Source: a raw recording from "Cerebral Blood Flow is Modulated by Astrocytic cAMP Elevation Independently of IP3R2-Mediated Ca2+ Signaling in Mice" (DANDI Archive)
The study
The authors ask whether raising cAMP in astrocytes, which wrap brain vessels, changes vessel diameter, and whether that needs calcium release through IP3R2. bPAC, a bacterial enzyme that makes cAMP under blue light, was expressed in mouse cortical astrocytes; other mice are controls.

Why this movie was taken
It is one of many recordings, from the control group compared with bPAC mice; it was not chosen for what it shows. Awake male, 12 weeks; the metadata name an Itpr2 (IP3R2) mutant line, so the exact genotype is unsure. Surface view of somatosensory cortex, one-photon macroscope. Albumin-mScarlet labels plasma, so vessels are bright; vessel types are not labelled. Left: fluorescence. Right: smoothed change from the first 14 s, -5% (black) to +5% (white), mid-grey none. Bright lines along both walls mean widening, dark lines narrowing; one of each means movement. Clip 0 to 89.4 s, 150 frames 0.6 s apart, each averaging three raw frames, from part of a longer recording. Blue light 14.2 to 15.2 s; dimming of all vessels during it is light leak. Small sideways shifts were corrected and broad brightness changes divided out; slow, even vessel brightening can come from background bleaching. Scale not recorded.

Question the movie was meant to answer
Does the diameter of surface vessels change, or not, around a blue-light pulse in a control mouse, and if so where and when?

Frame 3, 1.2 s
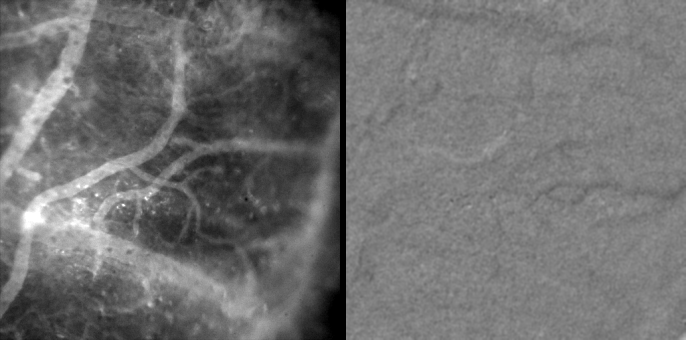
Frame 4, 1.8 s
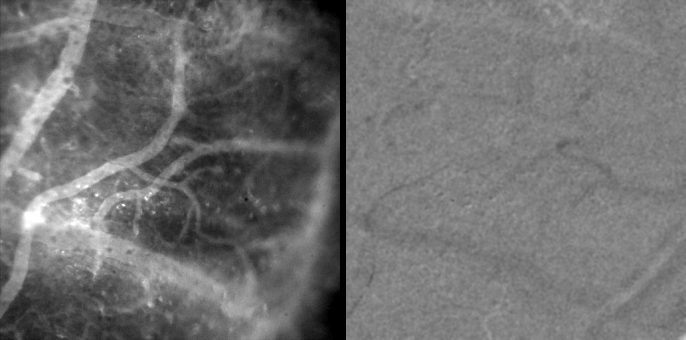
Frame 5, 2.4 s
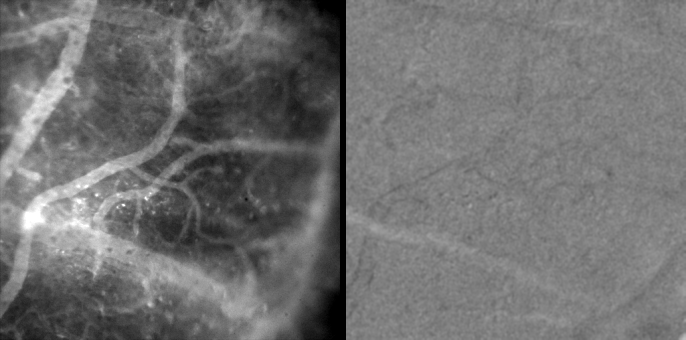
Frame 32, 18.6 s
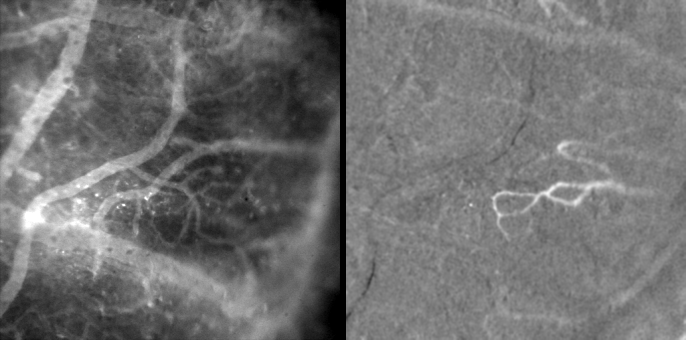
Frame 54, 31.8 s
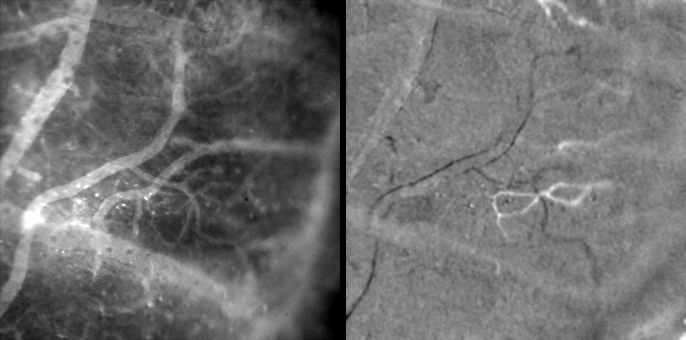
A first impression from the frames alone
A fast arterial dilation begins within the blue pulse although bPAC is absent. Seen: both walls carry strong bright lines at 15.0 s, the side branches join in, and the lines have largely gone by 17.4-18.6 s. Width measurements in the notes give 13-20% at 15.6 s, larger than the 3-11% of the other dilations. The left-hand trunk and broad lower vessel show no matching paired walls. Established: blue light alone can dilate cortical arterioles, and arousal or locomotion rapidly dilates pial arteries. Inference: a direct light effect or a startle-like response, neither of which needs bPAC-made cAMP; an early response in bPAC mice should have this component subtracted.

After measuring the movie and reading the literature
Light flash alone briefly widens brain surface arteries
In an awake mouse recorded as a control, a one-second blue flash was followed within about 1.5 seconds by a brief 14-17% widening of the main surface artery; three more control clips show a rise at the same moment, as near-identical published work does, but these movies do not show why.

What cannot be tested here comes first. There is one pulse per clip, and no sham pulse, eye shield, pupil or running record, or light dose. The cause of the response is therefore inferred, not shown.

The response itself is clear. All three stretches of the main artery that I measured widened by 14-17% at frame 27, from 0-1% at frame 24, and were back at baseline by about frame 32; a side branch reached 21%. The two walls moved apart and the result held at three thresholds. Because I drew the segments after seeing frame 27, I repeated the test with a template built from other times: the pulse response still exceeded every frame outside its window. Averaging three raw frames blurs timing but cannot separate walls, shift correction moves both together, and light leak is over by frames 27-28. The left trunk changed by only about 2%; the broad lower vessel was too noisy to judge.

One part of the finding fails. Frame 25, inside the pulse, shows 1-3%; the first clear frame spans light-off. Onset lies about 0.8-1.4 s after light-on, and 'begins within the pulse' is not resolved.

An arterial rise at frames 26-28 also occurs in 5 of 5 other movies, so in 4 of 4 control clips (3 mice) and 2 of 2 bPAC clips. No random alignment out of 100,000 matched this. Single clips are weaker: by the template test the response stands above all other times in only 3 of 6, rec_16130379 was already dilating, and rec_16130357 cannot be told from its own vasomotion.

That bPAC is unnecessary is thus supported. Why the arteries widen is not settled. I favour the awake animal noticing the light (about 60%), mainly because a near-identical published experiment reached that view and locomotion dilates these arteries with a similar delay. My own motion evidence is weak: after masking dilating vessels, a tissue step stood out at frame 25 in 2 of 6 movies and not in this one, and spontaneous dilations followed such steps in 6 of 30 cases, near chance. Direct relaxation of arterial muscle by blue light is documented and I give it about 25%; the related awake set-up was probably below its threshold, but the power used here is unrecorded.

It is not new. PMC10487464 reported a 17.9% arteriole increase in opsin-free awake controls under blue LED light and named both explanations. What remains is that 1 s of light suffices, and the onset estimate. The source paper could not be opened; its record lists controls and startle as comparisons. The practical point stands: early responses in bPAC mice need this component subtracted.

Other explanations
1. Direct photodilation of arterial muscle, about 25% as the main cause; a smaller contribution cannot be excluded. For: blue light dilates surface arterioles and spares veins in naive mice, and a 100 ms, 5 mW pulse gave 14%; motion evidence for startle is weak. Against: the published threshold was about 12-25 mW/mm2, while a related awake set-up used about 3 mW over 2x2 mm through thinned skull. The power used here is not in the record. Artery selectivity does not discriminate.
2. Another sensory cue from the lamp (sound, vibration, warmth), about 10%: inseparable from seeing the light here.
3. Artefact, about 3%: leak ends before frames 27-28, walls move apart, threshold does not matter. Against my dismissal: the left trunk also rose by 2%.
4. Spontaneous vasomotion coinciding with the pulse, about 2% for the main movie: the joint test rejects it (0 of 100,000), but with one pulse per clip it cannot be excluded for rec_16130357 alone (shift fraction 0.16), and the second clip of this mouse has larger spontaneous dilations (15.7% against 13.2%).
5. Astrocyte cAMP from bPAC: not needed, on the file labels only.

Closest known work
Nearest: PMC10487464 (opened). Same: awake mice, thinned skull, mScarlet-albumin plasma, macroscope, blue LED on somatosensory cortex; control C57BL/6 arterioles rose 17.9 +/- 1.2% (14 arterioles, 5 mice), opsin mice 14.5%, read as visual sensing and startle, with a direct light effect not excluded. Differs: 3 s light, 9-cis-retinal given, another opsin, a transient described as lasting about 10 s. Left as new: only that 1 s also suffices and that onset falls about 0.8-1.4 s after light-on, both minor.
PMC5290324 (opened): blue light dilates arterioles and spares veins in naive mice. Differs: fibre light at higher local intensity, two-photon width measurements in the olfactory bulb, ketamine-xylazine.
PMC7556878 (opened): locomotion rapidly dilates pial arterioles. Differs: no light stimulus.
PMC4686123 (abstract only): intracranial light activates the retina and alters behaviour. No vessels.

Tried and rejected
- Texture of the change panel as a motion proxy: dilation itself raises it.
- Tile motion: crashed once, then recovered an imposed 0.30/-0.20 px shift as 0.36/-0.19. My first reading, a jump before the dilation in 3 of 6 movies, did not survive masking dilating vessels: 2 of 6, main movie at the 91st percentile.
- Width against frame-to-frame motion over whole clips was mixed: up to 0.67 (rec_16130353), 0.31 (main), about 0.1 (rec_16130379), negative (rec_16130357).
- Broad vessels in the main movie and rec_16130369 gave untrustworthy widths. The vein-like vessel in rec_16130379 also varied, by up to 12% later in the clip.
- bPAC and control sizes not compared: two bPAC clips are too few.
- The first reader's contrast of 13-20% with 3-11% for other dilations holds in the main movie for the main artery; its side branch reaches 13.7% later, and it fails in the same mouse's second clip, where a spontaneous 15.7% exceeds the evoked 13.2%.

